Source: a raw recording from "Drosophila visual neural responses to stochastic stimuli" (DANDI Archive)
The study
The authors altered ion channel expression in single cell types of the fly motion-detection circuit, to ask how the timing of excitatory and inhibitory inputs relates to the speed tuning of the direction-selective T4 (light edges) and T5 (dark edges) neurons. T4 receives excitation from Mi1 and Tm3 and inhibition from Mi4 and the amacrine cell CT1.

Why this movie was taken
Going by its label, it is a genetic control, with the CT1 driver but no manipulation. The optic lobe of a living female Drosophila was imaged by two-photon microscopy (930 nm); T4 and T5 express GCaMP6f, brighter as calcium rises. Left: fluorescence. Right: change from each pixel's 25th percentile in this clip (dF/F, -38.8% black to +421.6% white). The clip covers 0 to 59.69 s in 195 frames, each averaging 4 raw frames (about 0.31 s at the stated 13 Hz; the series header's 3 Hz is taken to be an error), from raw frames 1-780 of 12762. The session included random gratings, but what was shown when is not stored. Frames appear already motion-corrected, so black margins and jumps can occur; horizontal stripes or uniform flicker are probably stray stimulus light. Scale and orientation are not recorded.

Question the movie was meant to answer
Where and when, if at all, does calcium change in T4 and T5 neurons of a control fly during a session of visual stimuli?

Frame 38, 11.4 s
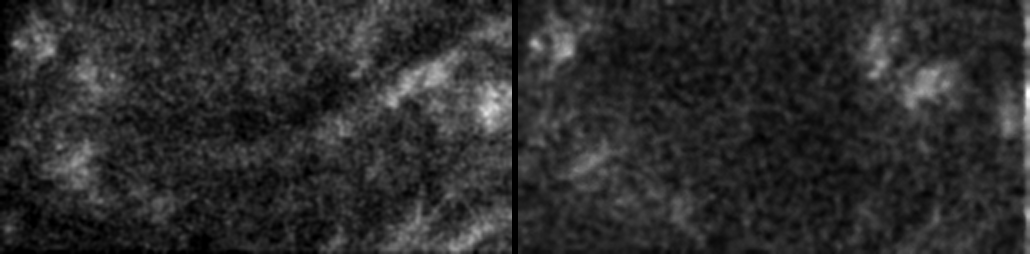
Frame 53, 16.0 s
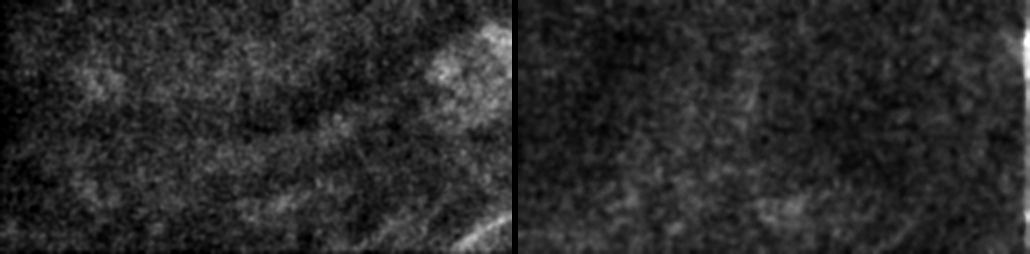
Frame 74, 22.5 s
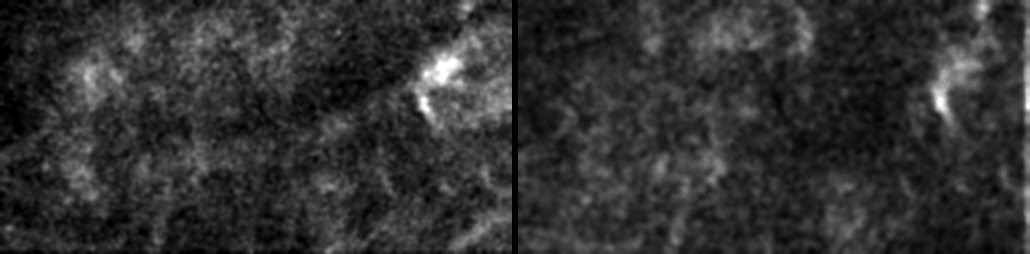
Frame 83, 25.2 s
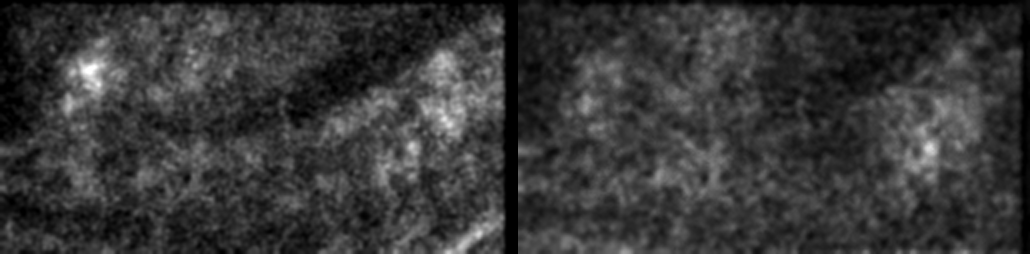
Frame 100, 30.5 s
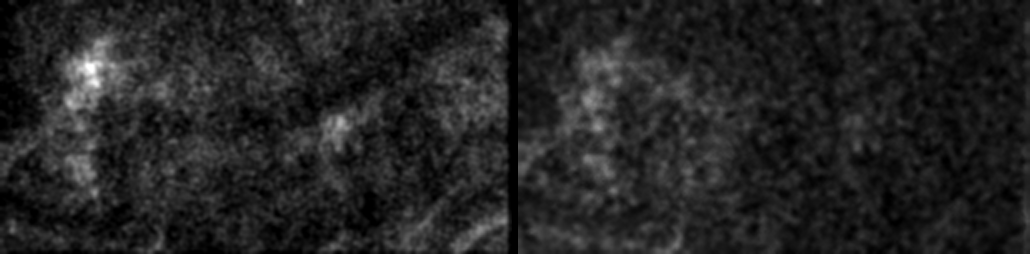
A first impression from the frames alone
Two adjacent regions carry waves in opposite directions, each strongly active for only one direction, as adjacent lobula plate layers would be. Seen: both waves toward the rounded neuropil are strong only on the far side of the band, and both waves away from it are strong only in the band. Known: T4 dendrites in the medulla and T5 dendrites in the lobula mix all four direction subtypes, whereas their terminals are sorted by preferred direction in the lobula plate. Inference: a stratum that travels strongly in only one of two directions is more likely a lobula plate layer than a dendritic layer, and the two regions could be layers of opposite preference. This goes beyond the notes, which left the layers unassigned. Only two waves per direction are available and the focal plane drifts.

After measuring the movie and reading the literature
Neighbouring brain layers prefer opposite directions of motion
In the fly's visual system two thin adjacent strips light up in sweeping waves, one mainly for leftward and the other mainly for rightward sweeps, which fits two known neighbouring layers tuned to opposite directions of motion, although no anatomical marker or stimulus log was available to prove it.

T4 and T5 neurons compute the direction of moving edges, and their terminals are sorted by preferred direction into lobula plate layers. The first reader proposed that a curved band and the neuropil on its far side are two such layers. What decides this could not be tested: there is no anatomical marker, stimulus log or single-type driver, each edge was swept once, and rightward sweeps precede leftward ones in all six movies.

What is seen: four travelling waves, two rightward and two leftward (mid-times 12.4, 24.6, 34.6, 46.8 s). The band responds 2.17 and 2.83 dF/F to leftward and 0.27 and 0.54 to rightward waves; the far strip 0.69 and 0.69 against 1.76 and 0.95. The preference index runs from +0.74 to -0.41 across about 50 px. Drift is at most 3.5 px. But neither strip is exclusive: non-preferred waves exceed every wave-free window in 22 of 24 held-out comparisons.

Held-out testing, choosing pixels on one wave pair and testing on the other, supports the leftward strip in 12 of 12 tests over six movies, two marginally. The rightward strip passes both tests in 3 of 6 movies, one of two in the main movie and 15982917, and neither in the CT1 RNAi fly 15982367. In the main movie its preference rests on the first wave. Direction maps show the two adjacent strips in 5 of 6 movies, and all six share the wave timetable, so a fixed opening stimulus is likely (inference).

Polarity adds weaker support. Background light rises, falls, rises and falls after successive waves clearly in 3 of 6 movies; it is tiny in one and depends on the region in two, including the main movie. If this is stray screen light, each direction was shown as a light and a dark edge. The leftward strip then prefers its direction for both polarities, as T4 and T5 terminals sharing a layer would, and unlike medulla or lobula dendrites, which hold one type and mix directions (known). I hold about 85% for lobula plate layers and 65% for layers 1 and 2.

Frame averaging cannot make opposite strips, though smoothing and depth of focus may inflate non-preferred responses; only the first minute was examined.

None of this is new. PMC8769539 maps oppositely tuned adjacent layers with the same indicator and moving edges; PMC13211874 opens T4/T5 recordings with such edges. The source paper could not be opened.

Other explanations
1. T4 or T5 dendritic layers (medulla layer 10, lobula layer 1), about 8%. For: no anatomy; incomplete direction preference; rightward strip fails some tests. Against: dendrites mix all subtypes, predicting little net preference and one polarity; the band's index is about 0.7 with both inferred polarities.
2. Order effect (adaptation, focal change), about 5%: rightward always precedes leftward, so a strip losing and another gaining responsiveness would mimic this, and the other movies share the order. Against: the band is visible during waves 1 and 2, the preference is pairwise consistent within flies, and drift is small in the main movie. Not excluded.
3. Polarity rather than direction preference, under 3%: the preferred direction of the leftward strip is the same for both wave pairs in 6 of 6.
4. Stray light or scan artefact, under 1%: the waves follow narrow curved strips and reverse; uniform light would not. Stray light does contaminate the background.
5. Within the lobula plate, layers 3 and 4 or a mixture instead of 1 and 2, about 20%: stimulus axis not stored.
Projection, averaging, excerpting: 4-frame averaging (0.31 s) blurs waves lasting about 2 s but cannot give opposite strips; 1 px smoothing and single-plane depth of focus can spread signal between strips about 25 raw px apart and so inflate non-preferred responses; 8-bit clipping would lower the brightest band values, against the effect; only 60 s of about 980 s (780 of 12762 raw frames) is used, with one sweep per edge, so tuning elsewhere is unknown.

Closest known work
Nearest: PMC8769539 (opened, passages): GCaMP6f in T4/T5 terminals in the lobula plate, ON and OFF edges; layers A and B average front-to-back and back-to-front, adjacent layers oppositely tuned, retinotopic. Same cells, indicator and result; differs in stimulus log, single-terminal ROIs and many planes. Nothing is left as new here beyond seeing it in this dataset without a log.
PMC13211874 (opened, passages): T4/T5 recordings 'always started by showing ON and OFF edges moving into four directions'; pixels assigned to layers A-D. Same kind of probe; other laboratory and question.
PMC5582866 (opened, passages): layer 1 front-to-back, 2 back-to-front, 3 up, 4 down, citing Maisak et al. 2013, which was searched for and not found.
PMC5047565 (opened, passages): T4/T5 terminals active in direction-specific sublayers, gratings and GCaMP5.
PMC10522332 (opened, passages): T4/T5 responses to gratings; less close.

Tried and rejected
Two scripts failed and were rerun. Tested and not supported: drift, chance (template null; shift null; wave-free windows), baseline-division effect (raw dF). Claims dropped: exclusive strips; firm rightward preference of the far strip in every fly; clean luminance steps in four other flies (now three clear, one under 1 grey level). The luminance regions were hand-set after seeing the movies and disagree with each other in the main movie and 2738. ROI choice in a check is held out by wave pair, but the pairs share a fly and one session. Layer order in 15982367 could not be resolved with a vertical axis.

